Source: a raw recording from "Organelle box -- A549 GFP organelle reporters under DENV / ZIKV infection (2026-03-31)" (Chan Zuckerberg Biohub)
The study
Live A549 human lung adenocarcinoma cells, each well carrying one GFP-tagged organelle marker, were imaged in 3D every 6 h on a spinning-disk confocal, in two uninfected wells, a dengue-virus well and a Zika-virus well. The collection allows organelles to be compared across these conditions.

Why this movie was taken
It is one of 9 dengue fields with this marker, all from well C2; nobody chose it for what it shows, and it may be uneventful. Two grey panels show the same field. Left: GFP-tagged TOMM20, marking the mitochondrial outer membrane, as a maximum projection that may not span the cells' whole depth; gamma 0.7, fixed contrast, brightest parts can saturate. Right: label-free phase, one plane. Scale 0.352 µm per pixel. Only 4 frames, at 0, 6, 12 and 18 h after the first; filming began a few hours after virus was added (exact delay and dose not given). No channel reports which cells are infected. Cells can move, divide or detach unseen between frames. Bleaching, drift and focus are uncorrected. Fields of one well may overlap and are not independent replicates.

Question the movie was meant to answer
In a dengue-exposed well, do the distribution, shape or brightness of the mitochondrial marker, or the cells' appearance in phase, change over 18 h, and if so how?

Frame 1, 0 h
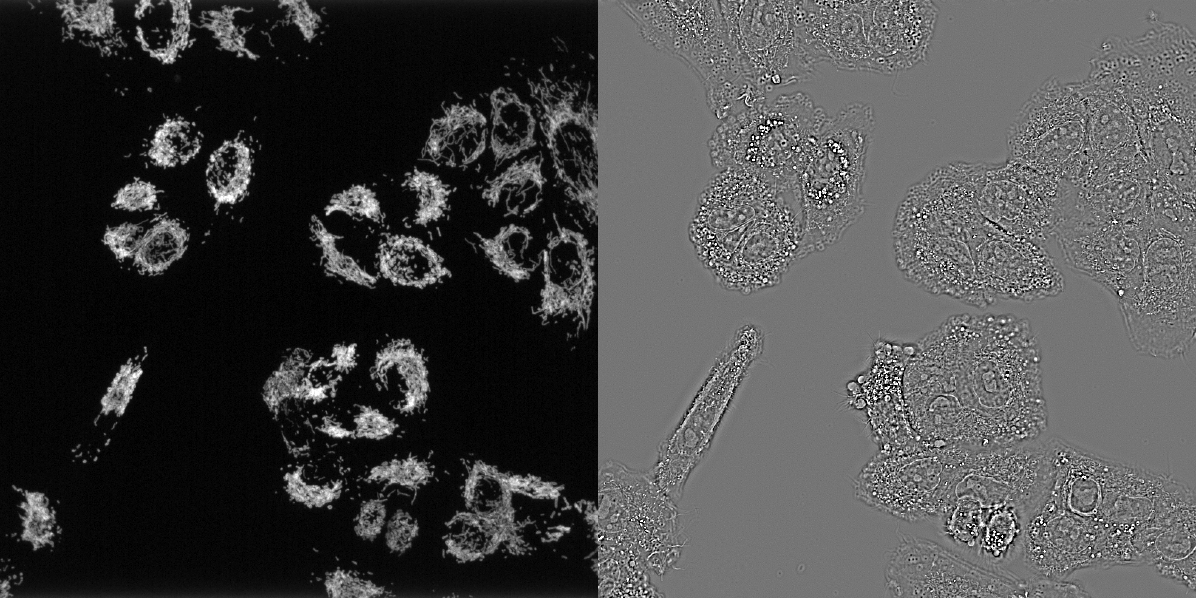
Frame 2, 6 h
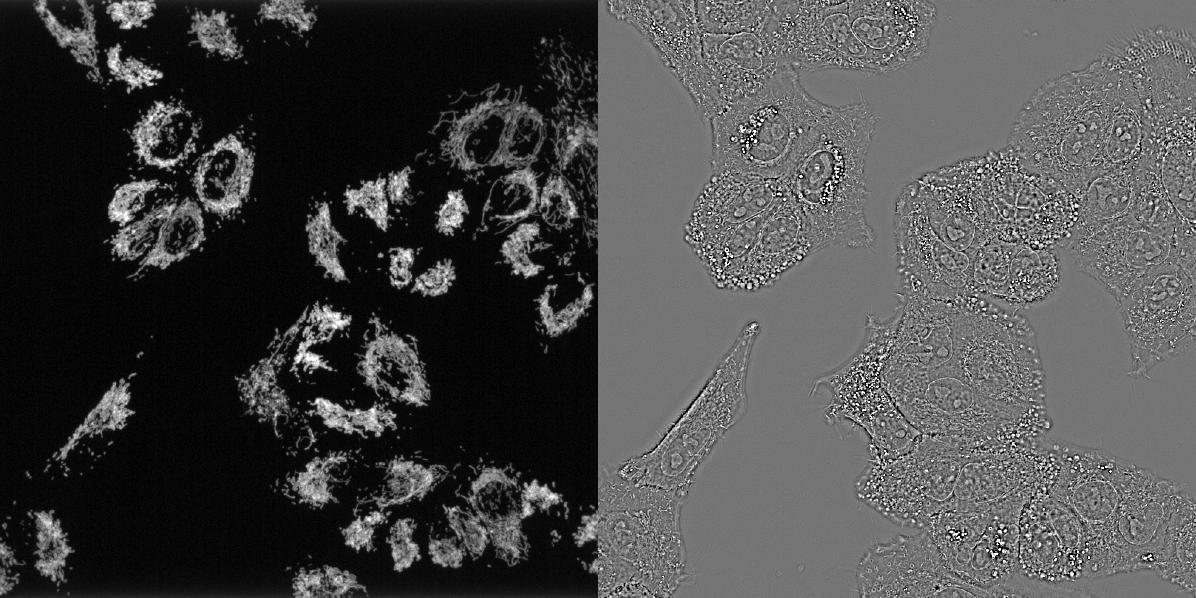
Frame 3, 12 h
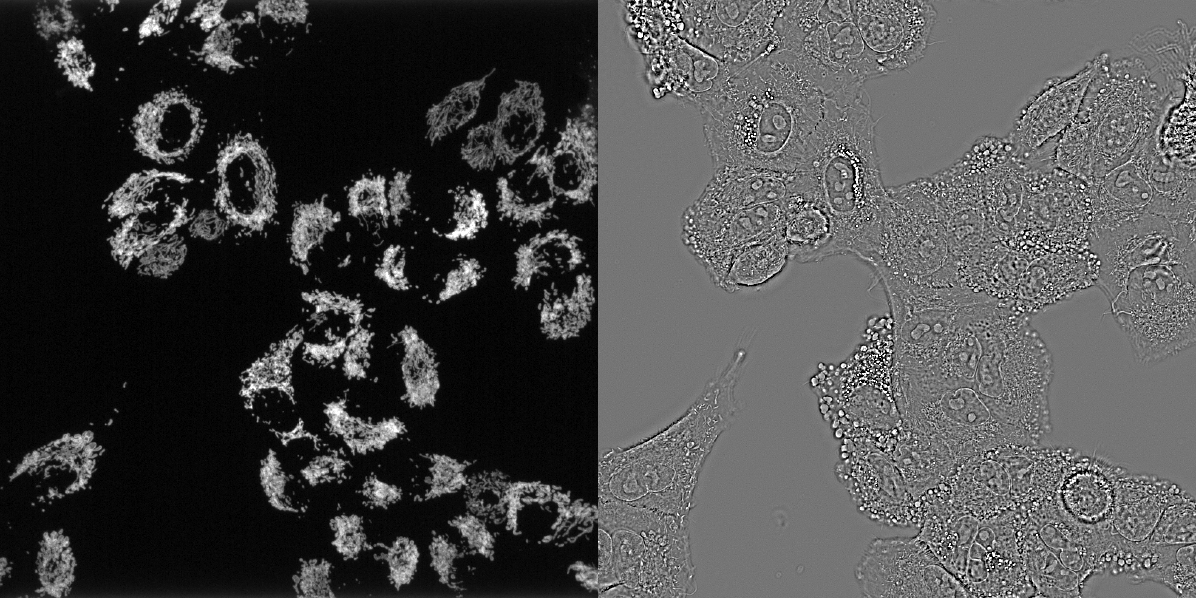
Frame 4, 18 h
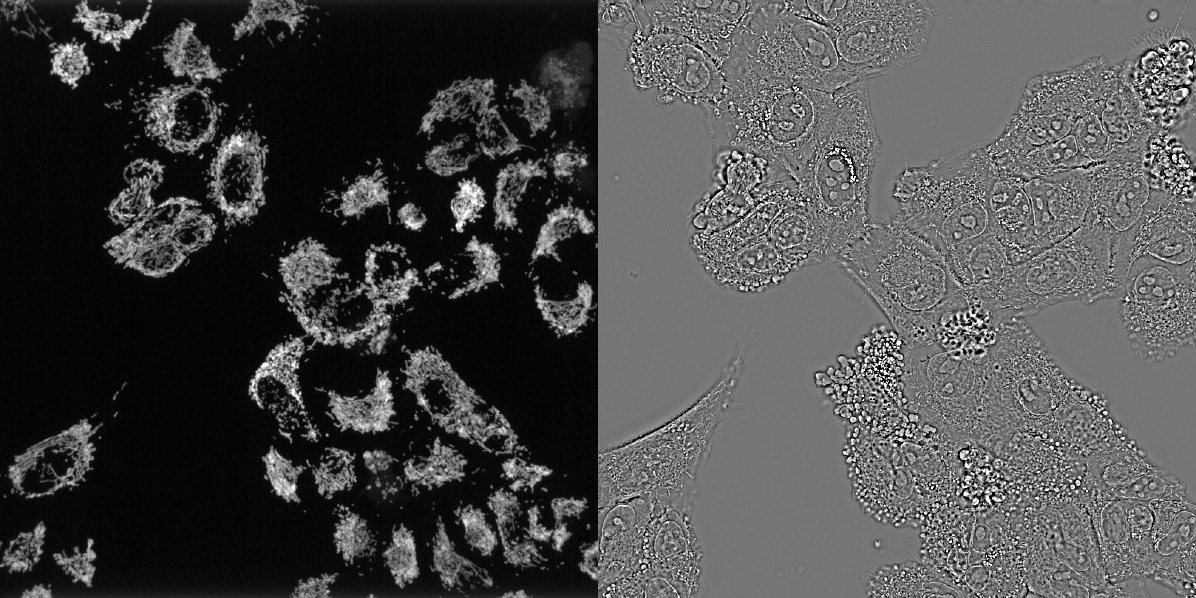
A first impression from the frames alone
A repeatedly blebbing cell builds a brighter, mesh-like mitochondrial network before part of it breaks into dots. The cell is beaded with blebs at 0 h, stretched with pointed protrusions at 6 h, then blebbed again at 12 and 18 h. Its TOMM20 goes from a dim, blurred network to thin filaments, then to a bright connected mesh around a rounded clear zone, and finally to mesh plus separate dots. Ordinary apoptosis usually finishes within hours of blebbing, so persistence over 18 h is unusual. My guess is sustained actomyosin contractility, with crowding of mitochondria explaining the brightness. Slow non-apoptotic death or an infected cell in prolonged stress are alternatives. Cell height within the projection could account for some of the brightening.

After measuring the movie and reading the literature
One blebbing cell's mitochondrial marker brightens over 18 hours
One cell in a dengue-exposed well is covered in surface bubbles in three of four snapshots over 18 hours and its mitochondrial marker becomes about 1.5 times brighter, but uninfected cells also bubble for hours, a persistently bubbling group elsewhere stays dim, and neither the cause nor any link to dengue is shown.

What could not be tested comes first. There is no death, contractility, membrane-potential or infection marker, and no full-depth sum, so cause is open. The claim concerns one cell in four snapshots.

The cell at the left edge of the central island carries a few round blebs at 0 h, is drawn into points with hardly any at 6 h, and is heavily blebbed at 12 and 18 h (spot counts 14, 1, 29, 30). Whether it blebbed continuously or in bouts is unknown.

Its mitochondrial marker brightens: mean 0.30, 0.29, 0.41, 0.44, with total about doubling between 6 and 12 h, while the field median stays flat. Outline and threshold do not change this. The step is unusual: 5 of 206 automatically matched object pairs in six movies brighten by 1.40 or more. All five are in virus-well fields, but 5 of 154 against 0 of 52 cannot carry a claim. A maximum projection that may miss part of the depth could produce this change if the cell's height shifted, and 6 h gaps leave identity likely but unproved.

The rest is weaker. The clear zone is the nucleus, already there at 6 h. The change from blurred to meshed is visible but unmeasured: my texture test found no change, then failed to separate visibly fragmented from filamentous cells, so it counts for nothing. The main mass stays 97-99% one piece, and separate lower pieces number 14, 10, 2, 19, so the late dots are partly a return to the early state.

Controls do not support a dengue reading. Lasting blebs were seen in 3 of 5 other movies, two of them uninfected: one cell ringed with blebs at 6 and 12 h was smooth by 18 h. In DENV_0 a blebbed group persisted for 18 h with dim mitochondria. Against my reading, bleb-like spots rise in the main field (7.1 to 15.3 per unit area) and late in DENV_8, and not in uninfected fields; but the counter picks up debris and all dengue fields share one well.

Re-spreading and a visible nucleus at 12 h favour a living, non-apoptotic blebbing cell. The last frame could equally be the start of death. In-plane crowding alone does not explain the brightening, because the area did not shrink. Contractility is untested.

Non-apoptotic blebbing with mitochondria kept out of blebs is known in stem cells, and spontaneous blebbing of a minority of tumour cells is known. Dengue in A549 is reported to impair mitochondrial fusion. No paper accompanies the record. What remains new is one cell's duration and brightness, both unexplained.

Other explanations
1. Slow or starting death at 18 h: about 18%. For: most blebs, dots and obscured nucleus at the last frame; granular dying cells nearby. Against: re-spread at 6 h, nucleus visible at 12 h, main mass still connected. No later frame.
2. Dengue-caused prolonged stress: about 10%. For: bleb-like spots per cell area rise in the main field (7.1, 6.8, 13.0, 15.3), slightly in DENV_0 (11.9 to 13.9) and late in DENV_8 (5.0 to 8.7), but not in uninfected fields (4.3 to 3.4; 6.5 to 7.5); all 5 large brightening steps are in virus-well fields, though 5/154 versus 0/52 is too few to separate. Against: debris is counted, one dengue well, no infection marker, cell already blebbed at the first frame, uninfected cells bleb too, ZIKV_4 flat (5.5 to 5.6).
3. Different cells at different times: about 7%. For: 6 h gaps, ambiguous borders. Against: same place and granular mass.
4. Projection artefact: local cell height or focus could produce the whole brightness and blur-to-mesh change; not excluded and included in the best explanation. A field-wide cause is rejected.
5. Mitochondria meshed around phase-bright granules: not supported; phase-GFP correlation 0.02, 0.08, 0.12, 0.17, not negative. No positive control was run, and phase is one plane.

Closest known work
Nearest: PMC6414319 (opened, passages): human embryonic stem cells show dynamic, non-apoptotic blebbing, mitochondria in cell bodies and not in blebs, potential intact, no caspase 3/7. Same: blebbing with mitochondria kept out. Differs: freshly plated stem cells, usually within an hour. Left as new: only a possible longer duration and a brighter marker, in one cell. 
PMC10778383 (opened): 0-5% of untreated HT1080 cells bleb spontaneously; induced blebbing is reversible; no mitochondria. 
PMC10329692 (opened): neuronal cells recover from blebbing and mitochondrial fragmentation after a stressor is removed; no virus. 
PMC5425256 (opened): vaccinia causes non-apoptotic contraction and blebbing, then re-spreading, in HeLa within hours; mechanism tested, different virus. 
PMC4696832 (opened): dengue impairs mitochondrial fusion in A549 at 24 h; predicts fragmentation rather than a brighter connected network. 
PMC4749172, PMC8042443, PMC3989058, PMC4328143: title and opening only; cells use or switch between blebs and lamellipodia.

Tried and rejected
Whole-field exposure, bleaching or focus as cause of brightening: rejected (field median 0.34-0.38, sharpness 0.24-0.25). Saturation, outline or threshold choice: rejected. Ordinary growth as full explanation: weakened by 206 matched pairs; I had first leaned on a few hand-read cells whose totals rise 1.5-1.7 fold over 12 h. Autocorrelation as evidence of unchanged texture: withdrawn, failed its control. Phase granules in mesh holes: not supported, no control. Blebbing alone predicts brightness: contradicted by the DENV_0 group. Bleb count as infection readout: not trusted.

